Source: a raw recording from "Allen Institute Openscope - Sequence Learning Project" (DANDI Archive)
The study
Head-fixed mice on a running wheel passively watch three 2 s greyscale natural movie clips (A, B, C) while two-photon calcium imaging covers four visual cortical areas at two depths each. Random-order sessions come before and after training sessions with the fixed sequence A-B-C.

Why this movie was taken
One of many recordings collected to compare activity across areas and training; this excerpt was not chosen for its content. Awake female mouse 688426 (146 days; Cux2-CreERT2;Camk2a-tTA;Ai93), anteromedial visual cortex (AM), 253 µm deep, one earlier training session, 6 min into this one, repeats 65-75 of 500. GCaMP6f in upper-layer excitatory neurons brightens when a cell fires. Left: fluorescence, fixed contrast. Right: dF/F against each pixel's median in this clip, black 0% to white +98%; flickering speckle is noise. 142 frames over 59.32 s, about 0.42 s each (4 raw frames averaged, so fast events blur); 1.19 µm per pixel; motion-corrected, smoothed, possibly rotated or mirrored. Clips run back to back: C from 0.8 s, A from 2.8 s, B from 4.8 s, each recurring every 6 s. Mean running speed per 3 s bin ranges from 0 to 36 cm/s: mostly 21-36 at 0-12 and 21-27 s, otherwise 0-12.

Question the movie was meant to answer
Which cells change brightness, when, and is there any relation to clip identity, sequence position or running?

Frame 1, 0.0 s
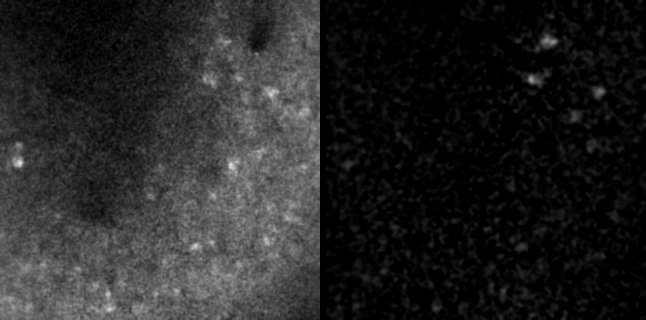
Upper-layer excitatory neurons of anteromedial visual cortex (AM) form the system here: pyramidal cells that receive visual input, including from primary visual cortex, and exchange signals with neighbours and other cortical areas. When one spikes, calcium enters through voltage-gated channels and binds GCaMP6f. The indicator brightens quickly, then fades over hundreds of milliseconds, so each flash is a delayed, smoothed trace of firing. In other recordings, visual cortical cells respond to natural movies sparsely and variably, and running and arousal change their gain. The experiment asks whether activity follows clip identity, the place in A-B-C or the animal's movement; after only one training session, any learned sequence effect may be slight.

Clip B is in its last 0.8 s and the mouse is running fast. A small group of cells is already active: three stand clearly above their own medians, clustered near a dark vessel-like gap, with a couple of weaker ones nearby. Most of the population is near baseline. Several somata look bright in raw fluorescence yet show little dF/F, so their brightness probably reflects high indicator content or sustained calcium. The large dim zone is probably shadowed by an overlying vessel, so silence there is hard to judge. One frame cannot separate clip-driven from running-related firing.

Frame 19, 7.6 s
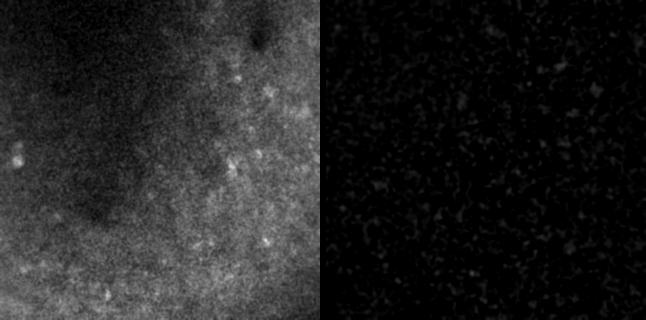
The AM population passes activity from one sparse set of cells to another instead of brightening together. The opening group fades early in clip C. About 0.9 s into C a soma at the tissue's lower edge fires strongly, and late in C a second soma, beside a small dark gap, joins it. A weaker cell lights at the upper margin of the dim zone, so that region is not wholly unreadable. All three are near baseline by mid-A, which fits brief bursts followed by calcium clearance. During A, a thin process lights up, probably a dendrite or axon, along with two lower cells, one of which was also active early in C.

One cell from the opening group fires again near B's onset, remains elevated late in B, then nearly fades in C. It is a candidate for B preference, though two presentations prove little, and its former partners are not clearly active late in B. The upper-margin soma flashes a second time about 0.4 s into the new C, making it a first C candidate. The mouse runs fast throughout, so running speed alone probably does not explain this turnover, though it may set gain. Now, later in C, the population is almost quiet.

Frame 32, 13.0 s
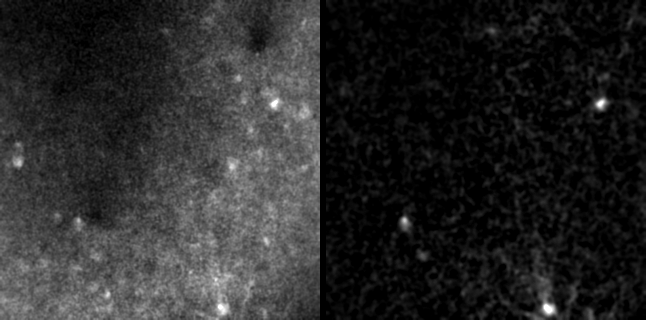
AM keeps handing activity to new sparse cells, now ending in a broader event as clip B gives way to C. Late in C one soma fires strongly, then nearly fades by early A. A stays sparse, with a faint cell inside the dim zone, then a lone soma near the tissue's lower edge. Early in B two separated cells light strongly and one weakly. In the second half of B two lower somata fire in turn, one at 11.8 s and its neighbour at 12.2 s; the second is still fading now. This turnover within one clip fits cells tuned to particular moments of the movie, but spontaneous firing fits too.

The current frame falls just after C's onset, so its calcium may include late-B spikes. Three other cells are bright, including a close neighbour of the late-C cell. A lower soma has a fan-shaped haze above it, probably its dendrites and surrounding neuropil. Fluorescence between the somata also rises together across the whole field, by about 4% on average and up to about 8% around that lower soma. Neuropil sums many axons and dendrites, and in V1 its fluctuations are coherent over at least 200 µm (PMC5519560), so this probably reports input shared by much of the area. The field does not shift sideways, but the mouse has just slowed, so clip change and arousal change remain confounded.

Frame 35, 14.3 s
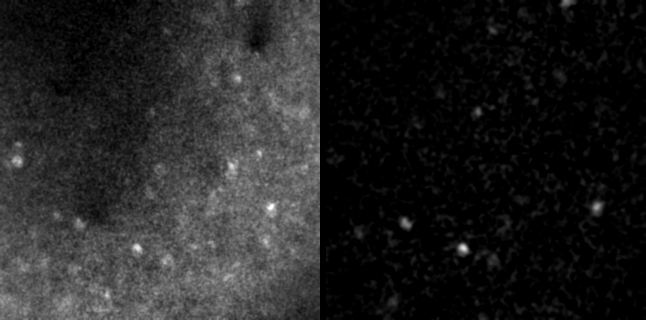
Through the first three-quarters of clip C, AM hands its firing on cell by cell. The two cells that were brightest at C's onset, one in the upper tissue and the lower soma with its fan-shaped haze, decay to near baseline within about a second, so much of their calcium probably came from spikes around the B-to-C change. The soma at the tip of the dim zone instead keeps rising, peaks about 0.7 s into C, then fades. The soma at the zone's upper margin peaks alongside it and is nearly gone by now. That same soma lit late in the first C and early in the second, so it has now fired in three C presentations running and in no other clip, at different moments within C. Two others build later: a lower soma, now the strongest, and one on the far side that brightens more gradually.

These staggered peaks fit cells driven by successive moments of the clip, but for most of them one presentation cannot exclude spontaneous firing. Slow running does not silence the population. The haze and the shared background rise fade faster than the soma, consistent with brief dendritic or neuropil activity.

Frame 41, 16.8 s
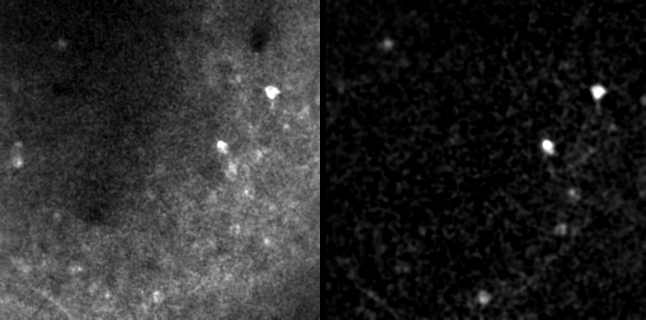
AM goes nearly quiet through the first half of clip A, then recruits a new set of cells as A gives way to B. The lower soma that led in late C decays over about a second, while a close neighbour peaks at the end of C and fades early in A. Late in A, a soma near the tissue's lower edge flashes briefly. A cell beside the small dark gap begins weakly, becomes intense and stays so, suggesting a burst or continued spiking.

At B's onset a second soma appears abruptly with a short process, probably a proximal dendrite filled with calcium. It is the opening-group cell that was active in late B and again at the next B's onset; it missed the third B, so its B preference is strengthened but not reliable. Weaker cells join, one deep in the dim zone, along with a thin neurite. Fluorescence between the somata again rises across the whole field for about one frame, by nearly 4% on average, as it did at 13.0 s. Both rises follow a clip change during slow running, so they may be shared visual input arriving in the neuropil, or spontaneous population events. The gap-side cell's earlier start means B cannot have triggered it; the others could reflect late-A or first-B spikes. Fast running is not needed for strong events.

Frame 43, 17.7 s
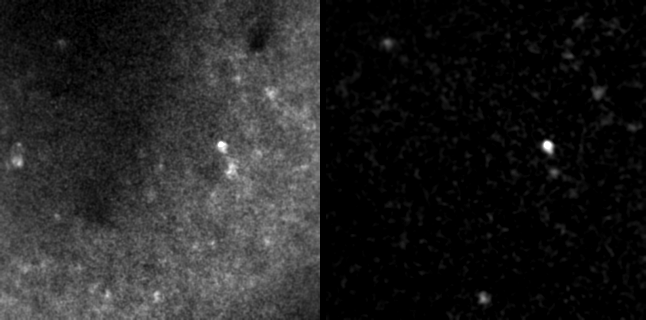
The active AM group thins out during the first half of clip B, and its members separate by how long they fire. The soma that appeared at B's onset loses its process signal first, is still bright at 17.2 s, and is nearly gone by 17.7 s, as expected from one brief burst followed by calcium clearance. The gap-side cell stays intense throughout. Since GCaMP6f let its neighbour fade in under a second, this cell is probably still spiking, although slower calcium removal or a signal above the display ceiling could hide some decline.

Just beside it, a cell with high resting fluorescence rises modestly at 17.2 s and then weakens, so it joins late and briefly; this could be shared input or chance. The dim-zone cell and the soma near the lower edge persist weakly, while the thin neurite and diffuse haze fade, consistent with a short-lived input around the clip change. Running remains slow, so it offers no obvious cue for these different time courses.

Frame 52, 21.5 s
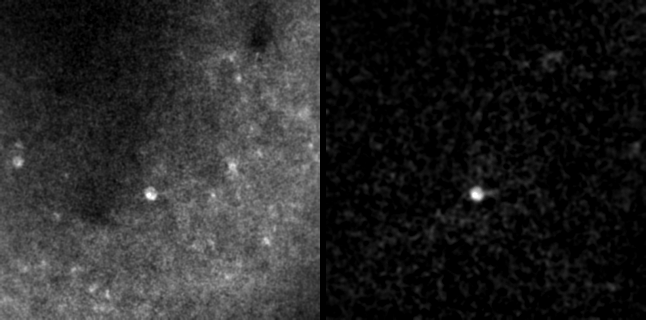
AM's active set empties out across the B-to-C change, falls almost silent at A's onset, then restarts with a single cell. The gap-side cell stays bright through B into early C and is nearly gone by 20.2 s. Its roughly three seconds of activity span three clips, which argues for prolonged firing rather than response to a single clip. It drops quickly once it stops, so slow calcium clearance alone is unlikely to explain the plateau.

Around C's onset a soma at the lower tissue edge peaks and fades within about a second, alongside a weaker cell below the gap. This is the soma that carried the fan-shaped haze at 13.0 s, so it has fired at two successive C onsets. The B-onset cell keeps a low signal into early C. Its close neighbour, about 14 µm away, then flares late in C and is gone by 21.0 s. That neighbour also fired at the previous C's onset, so it is a C candidate with variable timing. The upper-margin soma rises only weakly late in this C.

At 21.5 s, a soma bordering the dim zone fires with a short process, probably its proximal dendrite. Running has just sped up, yet only this cell responds strongly, so there is no broad gain increase so far.

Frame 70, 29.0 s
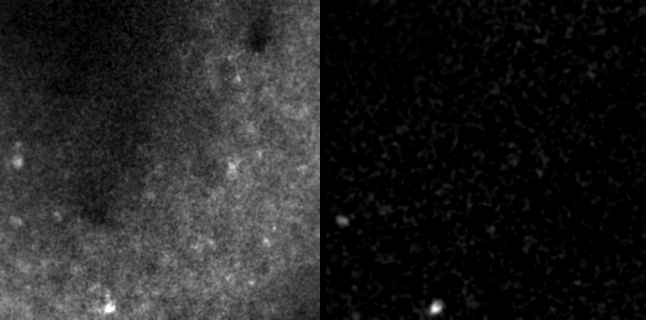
AM stays sparse, but the soma bordering the dim zone now fires twice. Its early-A event is back to baseline by 22.7 s; midway through B it fires much harder, dips at 25.2 s in C, brightens again at 25.7 s and is only faint at 26.5 s. The rebound needs new spikes, so this is at least two bursts rather than one slow decay. It is quiet midway through the next A, so neither a simple clip preference nor a reliable A response fits; both events came during fast running, which may have raised its gain.

Other neurons take brief turns: one in the upper tissue in mid-B and one inside the dim zone early in C. The soma at that zone's upper margin fires strongly late in C, so it has now lit in all five C presentations, once weakly, and in no other clip. The lower-edge soma that led early in the first C is active in mid-B, then more strongly as the next A gives way to B, with a weak cell across the tissue. Its moments differ, and the second may include late-A spikes, so B preference is only tentative. The population falls nearly silent both at fast running (22.7 s) and after slowing (27.8 s), so speed alone does not set activity.

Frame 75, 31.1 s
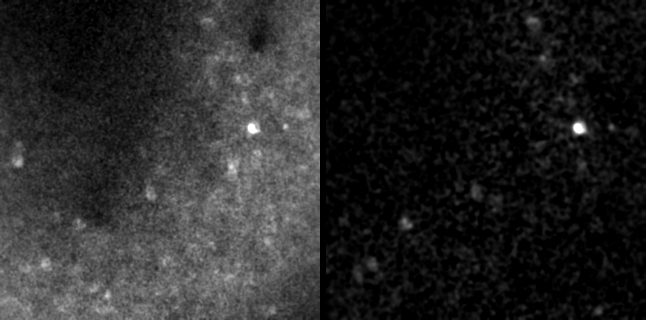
AM's active set runs down through clip B, then several neurons activate within about one frame as C begins. The lower-edge soma fades steadily over nearly two seconds, and its weaker partner across the tissue is almost gone by 29.9 s. Both look like calcium clearing after firing around the A-to-B change, with little sign of renewed bursts. Among the few weak cells from mid to late B, one lies near the dim zone's upper margin; it is not the soma that has fired in each C.

At 31.1 s, about 0.3 s into C, a soma near the far side jumps from baseline to the strongest signal in the field, probably a burst. Weaker cells join it near the dim zone's tip, in the upper tissue and lower down; one beside the dim zone had begun faintly by 30.7 s. Fluorescence between the somata rises about 3% across the field, most in the upper tissue, so the event reaches well beyond the few bright cells. This recalls 13.0 s, again just after C's onset, making the clip change a plausible shared cue. The previous C onset recruited few cells and no background rise, so any such response is unreliable. Running is slow.

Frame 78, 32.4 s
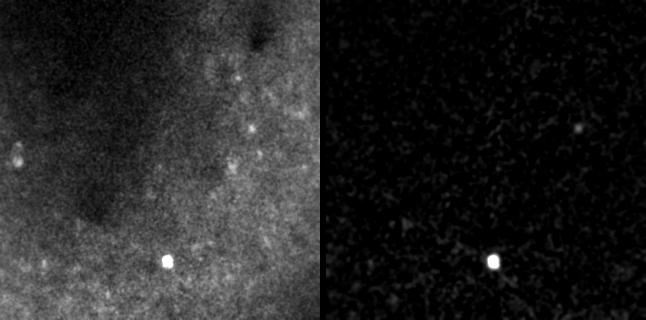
AM's scattered response at C's onset collapses within about a second, and firing concentrates in one neuron. The far-side soma that led at 31.1 s fades step by step and is only faint at 32.4 s, a time course that fits one burst followed by calcium clearance. Its weaker partners drop out sooner: the cell near the dim zone's tip lasts until 31.6 s, joined briefly by a weak cell nearer the tissue's margin, and both are close to baseline by 32.0 s. The upper-margin soma, lit in each of the five earlier C presentations, stays dark in this one.

A lower soma, at baseline at 31.1 s, fires strongly by 31.6 s, then brightens further and stays intense late into C. Faint thin lines extend from it at 32.0 s, probably calcium-filled dendrites, and are weaker by 32.4 s. Its plateau suggests repeated spikes, though display saturation could hide a decline. Its delay points to a mid-C feature rather than the clip change, but spontaneous firing fits too. It is not the lower soma that led at this point in C at 14.3 s, which lies nearly 40 µm away and is barely active now, but the neighbour that peaked weakly at the end of that clip.

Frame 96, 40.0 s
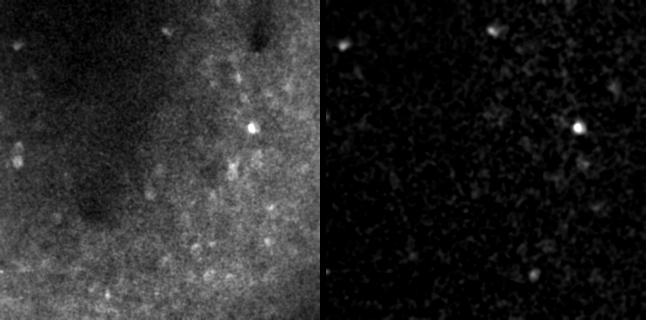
AM keeps handing activity between small groups of cells during mostly slow running, and two candidate C responses fail to repeat. At the C-to-A change the background between somata rises again, by about 3% and most in the lower tissue, as several weak cells light. The lower soma that plateaued in late C declines through A, then brightens weakly until 36.2 s in B, so a few further spikes probably occur. It stays quiet in the next C, weakening the mid-C explanation. In mid-A a lower-edge soma, which also fired late in A at 16.0 s, and one in the upper tissue fire. By B's onset, a neighbour of the plateau cell, with a short process that is probably a dendrite, and another far-side soma have joined; both dim by mid-B, and the neighbour fires again late in B.

As the next C begins, a soma at the far edge flares, the soma bordering the dim zone surges by 37.4 s, and the second far-side soma fires again in mid-C. The cell at the dim zone's tip, lit early in C at 13.5 and 31.1 s, stays dark, so its C response is unreliable. The far-side soma that led after the last C onset is also silent at 37.4 s, but fires strongly midway through A at 40.0 s. The upper-margin soma is weak late in C, then fires in mid-A at 40.0 s, its first clear event outside C. A soma beyond the dim zone spans late C to A.

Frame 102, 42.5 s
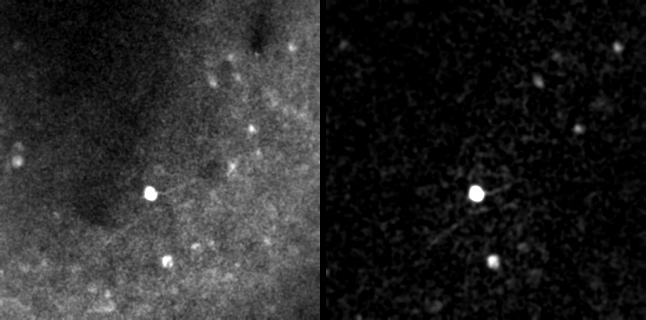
AM hands its strongest firing from the far-side soma to one bordering the dim zone as A gives way to B. The far-side cell stays intense from mid-A to mid-B, then fades within about a second, so spiking probably continued before stopping. The bordering cell carries a weak signal from late A, perhaps a few spikes. About 0.9 s into B it surges, probably in a burst, and stays intense; by 42.5 s a thin process reaches from it, and a fainter line lies on its other side, both probably calcium-filled dendrites.

This is the cell that fired hard in mid-B at 24.0 s during fast running, so it becomes a B candidate, though it also fired in A at 21.5 s and in C at 37.4 s. Its slow-running events weaken the idea that it needs speed. A lower soma joins late in B and is still brightening. The lower-edge soma that fired around 29 s flashes at the A-to-B change and is weak within a second. It also fired, more weakly, late in the previous A, so it has now been active around three successive A-to-B changes, sometimes before B begins. The mid-A cells otherwise fade.

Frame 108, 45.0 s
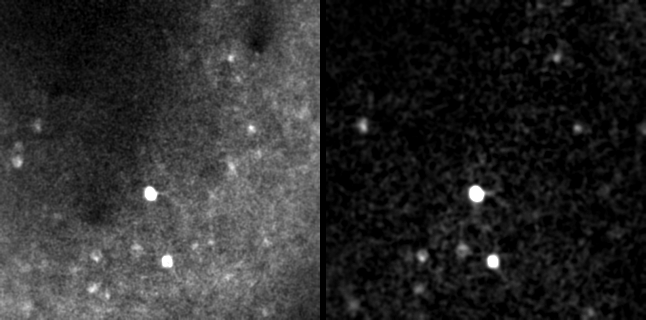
Two AM neurons fire again while other cells take brief turns through clip C, and the clip ends in the broadest event so far. The soma bordering the dim zone loses signal and its visible processes until about 43.8 s, then brightens again through late C and is intense at A's onset, with a short process back in view. Such a reversal needs new spikes, probably a second burst that refills the proximal dendrite with calcium. Firing in late C weakens its simple B preference. The lower soma dips at 42.9 s, recovers by 43.8 s and is strongest at 45.0 s, suggesting repeated bursts.

Near C's onset, a far-side soma already active in B flares; the upper-tissue soma that fired in C at 13.0 and 20.2 s peaks about half a second later, and both fade within about a second. The upper-margin soma also fires moderately, again in C. A lower-edge soma follows in mid-C and is dimmer by 45.0 s. As A begins, weak cells appear inside the dim zone and lower down, and fluorescence between somata rises across the whole field, by nearly 6% on average and up to 9% in the lower tissue. That is shared activity in neuropil and cells together. The clip change may have cued it, but the background was already climbing in late C, and running is slow.

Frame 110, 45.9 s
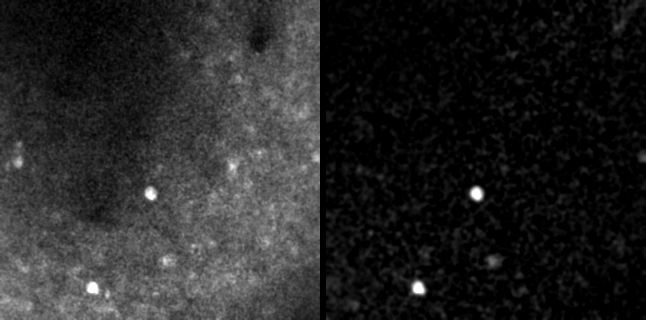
The active AM group contracts during the first half of clip A as the cells lit around the C-to-A change fall quiet and one neuron fires anew. The lower soma that surged at 45.0 s loses at least a third of its signal by 45.4 s and is weak by 45.9 s, as expected from a burst that ended near A's onset. The weak cells inside the dim zone and lower down last one frame longer and are near baseline by 45.9 s, while the field-wide background rise falls from nearly 6% to 2%. The shared event was therefore brief.

The soma bordering the dim zone stays bright but begins to weaken, and its process signal is gone by 45.4 s. Its spiking has probably slowed or stopped, with calcium clearing sooner from the thin dendrite than from the large soma, though faint processes are harder to detect.

A lower-edge soma, weak at A's onset and near baseline at 45.4 s, is intense at 45.9 s, about 1.1 s into A. That jump implies a fresh burst rather than leftover calcium. The same soma fired in A at 16.0 and 33.7 s, so it is a tentative A candidate, but it also fired in mid-C just before this.

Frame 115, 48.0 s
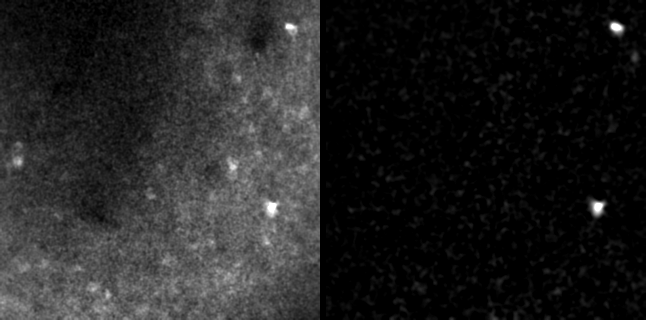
AM replaces its active pair as clip A gives way to B. The soma bordering the dim zone drops sharply by 46.3 s and is almost gone by 47.1 s, confirming that its spiking had stopped. It is still quiet 1.1 s into B, past the point where it surged in the previous B, which further weakens its B preference. The lower-edge soma stays intense until 46.3 s, then clears within about a second, as expected after a short burst.

Two other neurons take over. A cell beside the vessel-like gap is faint through mid-A, intense by 47.1 s and still intense at 48.0 s. It has shown no comparable event before, so its start at B's onset is a single observation, and it is not the gap-side cell that fired around this change at 16.8 s, which stays silent. A far-side soma, also active around 35 and 38 s, begins weakly around the change and surges by 47.5 s, with short extensions that are probably proximal dendrites. A weaker lower cell peaks at 47.1 s and fades. The other lower-edge soma, active around the three preceding A-to-B changes, does not fire here. Running is slow, so this handover does not need fast running.

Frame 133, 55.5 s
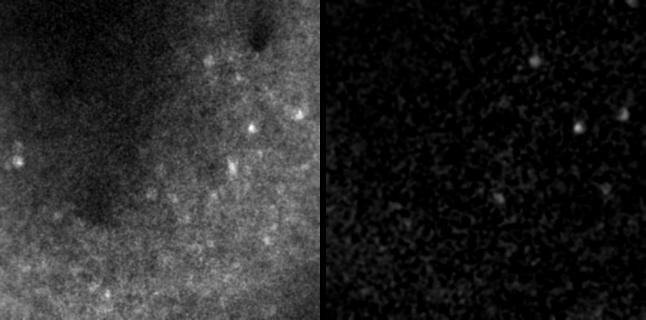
AM falls almost silent just after C begins, then rebuilds its activity through scattered cells. Of the somata intense at 48.0 s, one is at baseline and the other only faint by 49.2 s, so their bursts ended during late B. That quiet moment, about 0.3 s into C, further weakens the idea that C's onset reliably recruits a group.

Late in C the soma at the dim zone's upper margin fires again, its eighth of nine C presentations, and the cell with high resting fluorescence rises modestly, as it did more strongly late in the first C; both are quiet by mid-A. The lower-edge soma that fired around the 28.8 and 40.8 s changes then starts about 0.8 s into A and peaks before B, so B did not start its firing. It has now been active around most recent A-to-B changes, making late A to early B its best-supported timing. It fades by mid-B.

Early in B the far-side soma that led at 31.1 and 40.0 s fires strongly and decays. Late in B an upper-tissue soma becomes the brightest of four separate cells. It weakens into C while the far-side soma brightens again and another far-side cell joins. Running stays slow, offering no simple cue.

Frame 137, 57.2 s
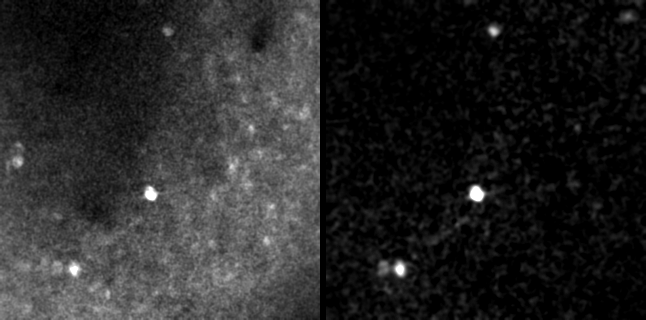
AM's somata fall nearly silent about 1.1 s into clip C, then a new, stronger group builds across the C-to-A change. The scattered cells active at 55.5 s are mostly near baseline by 56.0 s, with one far-side cell lingering weakly. The background between somata does not follow them: it climbs from C's onset to about 4% at 56.4 s across most of the field, so neuropil input rises while few cell bodies fire.

Late in C, the soma at the dim zone's upper margin appears abruptly, stays intense for two frames, then weakens, as a burst would. It has now lit in nine of the ten C presentations, twice weakly, and outside C only once, in mid-A at 40.0 s. It fires either early in the clip or near its end, so it is the best C candidate in the field.

A soma below the dim zone starts firing in late C and is intense by 56.8 s, so A did not trigger it; a neighbour joins weakly at 57.2 s. The soma bordering the dim zone appears around A's onset and brightens further, implying continued spiking. A faint line below it may be a dendrite. This cell was also active at 21.5 and 45.0 s, so firing near C-to-A recurs, but not every cycle. Running is slow, so it offers no ready explanation.

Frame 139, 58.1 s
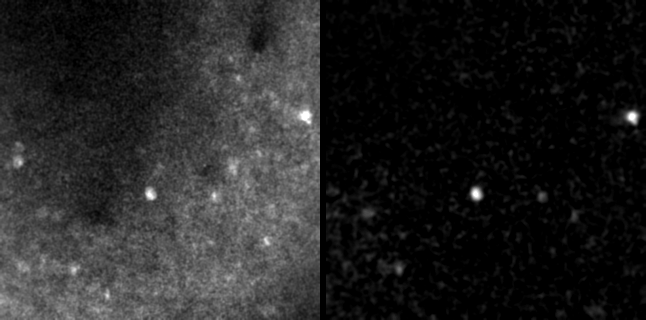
AM's C-to-A group winds down through the first 1.3 s of clip A, and a far-side neuron takes over. The cell at the dim zone's upper margin is nearly gone by 57.6 s. The soma below the dim zone fades over about a second, while its close neighbour brightens to a peak at 57.6 s and then drops near baseline. Because these adjacent cells peak at different times, a shared signal or movement does not easily explain them; each probably fired its own brief burst.

The soma bordering the dim zone stays intense until 57.6 s, then visibly weakens, so its spiking has probably slowed or stopped. The faint line below it went first, as a calcium-filled dendrite might.

A soma at the far edge jumps from near baseline to intense at 58.1 s, implying a fresh burst. It is not the far-side soma that fired mid-A at 40.0 s, but the cell that flared at C's onset at 37.0 s, so it shows no consistent clip preference. No lower-edge soma is strongly active yet. Running remains slow.

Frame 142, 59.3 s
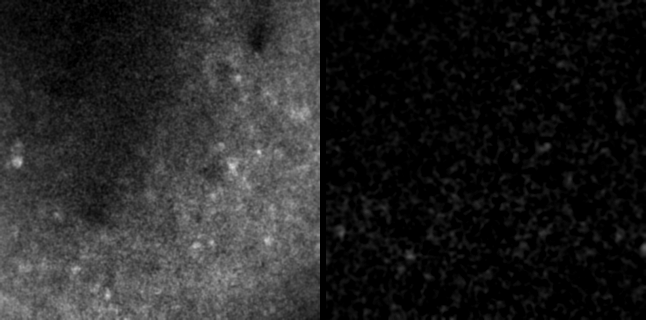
AM's activity runs down as clip A gives way to B, leaving the population nearly silent about 0.4 s into B. The soma bordering the dim zone loses most of its signal by 58.5 s and is faint by 58.9 s, so its spiking has stopped and calcium has cleared. The far-edge soma is still bright late in A but near baseline one frame later. Several other cells in this field lost about four-fifths of their signal in one frame, so this fall is ordinary GCaMP6f clearance after firing stops.

The gap-side soma that led across the A-to-B change at 16.8 s flashes moderately at 58.9 s and is almost gone by 59.3 s. It fires around this change in only two of ten cycles, once for seconds and once for a frame, and late-A spikes are possible, so A-to-B timing is a weak candidate. A partly cropped cell at the tissue's far edge stays weakly active. No lower-edge soma fires, so the late-A-to-early-B candidate fails here. Across this minute, sparse, variable turnover dominates; the upper-margin soma's firing in C is the clearest exception.

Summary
Upper-layer excitatory neurons in AM combine visual, cortical and state-related input; each spike burst admits calcium, which GCaMP6f reports with a lag. Through the movie, they fire as small, changing groups while most cells stay near baseline. In this genotype many single spikes go undetected (PMC8060029), so dark cells may still fire. Many bursts clear within about a second. Others last longer: a gap-side cell is bright from about 16.4 s into early C, and the soma bordering the dim zone is near its ceiling from 41.7 to 45.9 s, dipping and refilling once. That soma is recruited repeatedly, including at 21.5, 24.0, 37.4, 41.7, 45.0 and 57.2 s. Near-silent intervals separate these episodes, for example at 22.7, 27.8 and 49.2 s, and the minute ends nearly silent at 59.3 s. Besides single cells, the background between somata rises together across the field by 3-6% at 13.0, 16.8, 31.1, 32.8, 45.0 and 56.4 s, probably shared neuropil activity.

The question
The movie shows which cells fire and when, and one cell follows clip identity. The soma at the dim zone's upper margin lights in nine of ten C presentations, twice weakly, and elsewhere only at 40.0 s, in A. In other recordings of this field, a cell at the same place fires in four of seven C presentations in random order before training, with no onset in A, B or grey; two days after this movie it fires mainly in C again, on three of ten presentations. With random order, sequence position cannot explain that, nor can training. Other candidates are weaker: an upper-tissue soma fires three times, all in C (13.0, 20.2, 43.3 s); an opening-group cell favours B (0.0, 5.5, 16.8 s); a lower-edge soma is active around most A-to-B changes between 23 and 53 s. Broad recruitment at C's onset at 13.0 and 31.1 s fails at 49.2 s. Strong single-cell firing occurs at both speeds, but fewer cells are bright during fast running (about 1.7 per frame against 3.7), and all six background rises fall in slower periods. Two running bouts make this only a hint.

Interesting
First, the field-wide background rises are strongest in different regions each time, and most peak within a frame or so of a clip change. Screen light would repeat every cycle, and the field does not shift. They could be visual input or spontaneous population events, since neuropil fluctuations in V1 are coherent over at least 200 µm (PMC5519560). Some Ai93 genotypes also show interictal-like events (PMC5604087), though those exceed 10% in widefield imaging. I am confident the rises occur, not of their cause. Unaveraged frames, local field potential and all 500 repeats would distinguish these.

Second, neighbouring somata below the dim zone peak in succession between 56.8 and 57.6 s. They may receive different inputs or share input with different thresholds. I am fairly sure their peaks differ, but unsure of the cause. Neuropil-corrected traces over all repeats, then single-cell holographic stimulation, could test repeatability and coupling.

Third, a pair of somata at the tissue margin stays bright in the raw images throughout with under 10% dF/F. In the recording five days earlier, the brighter one flares for about 14 s with its dendrites filled, so it can still signal calcium. High resting brightness could mean excess indicator, raised calcium or tonic firing. I am confident of the pattern, not its cause. Nuclear-filling checks and targeted electrophysiology could distinguish these.

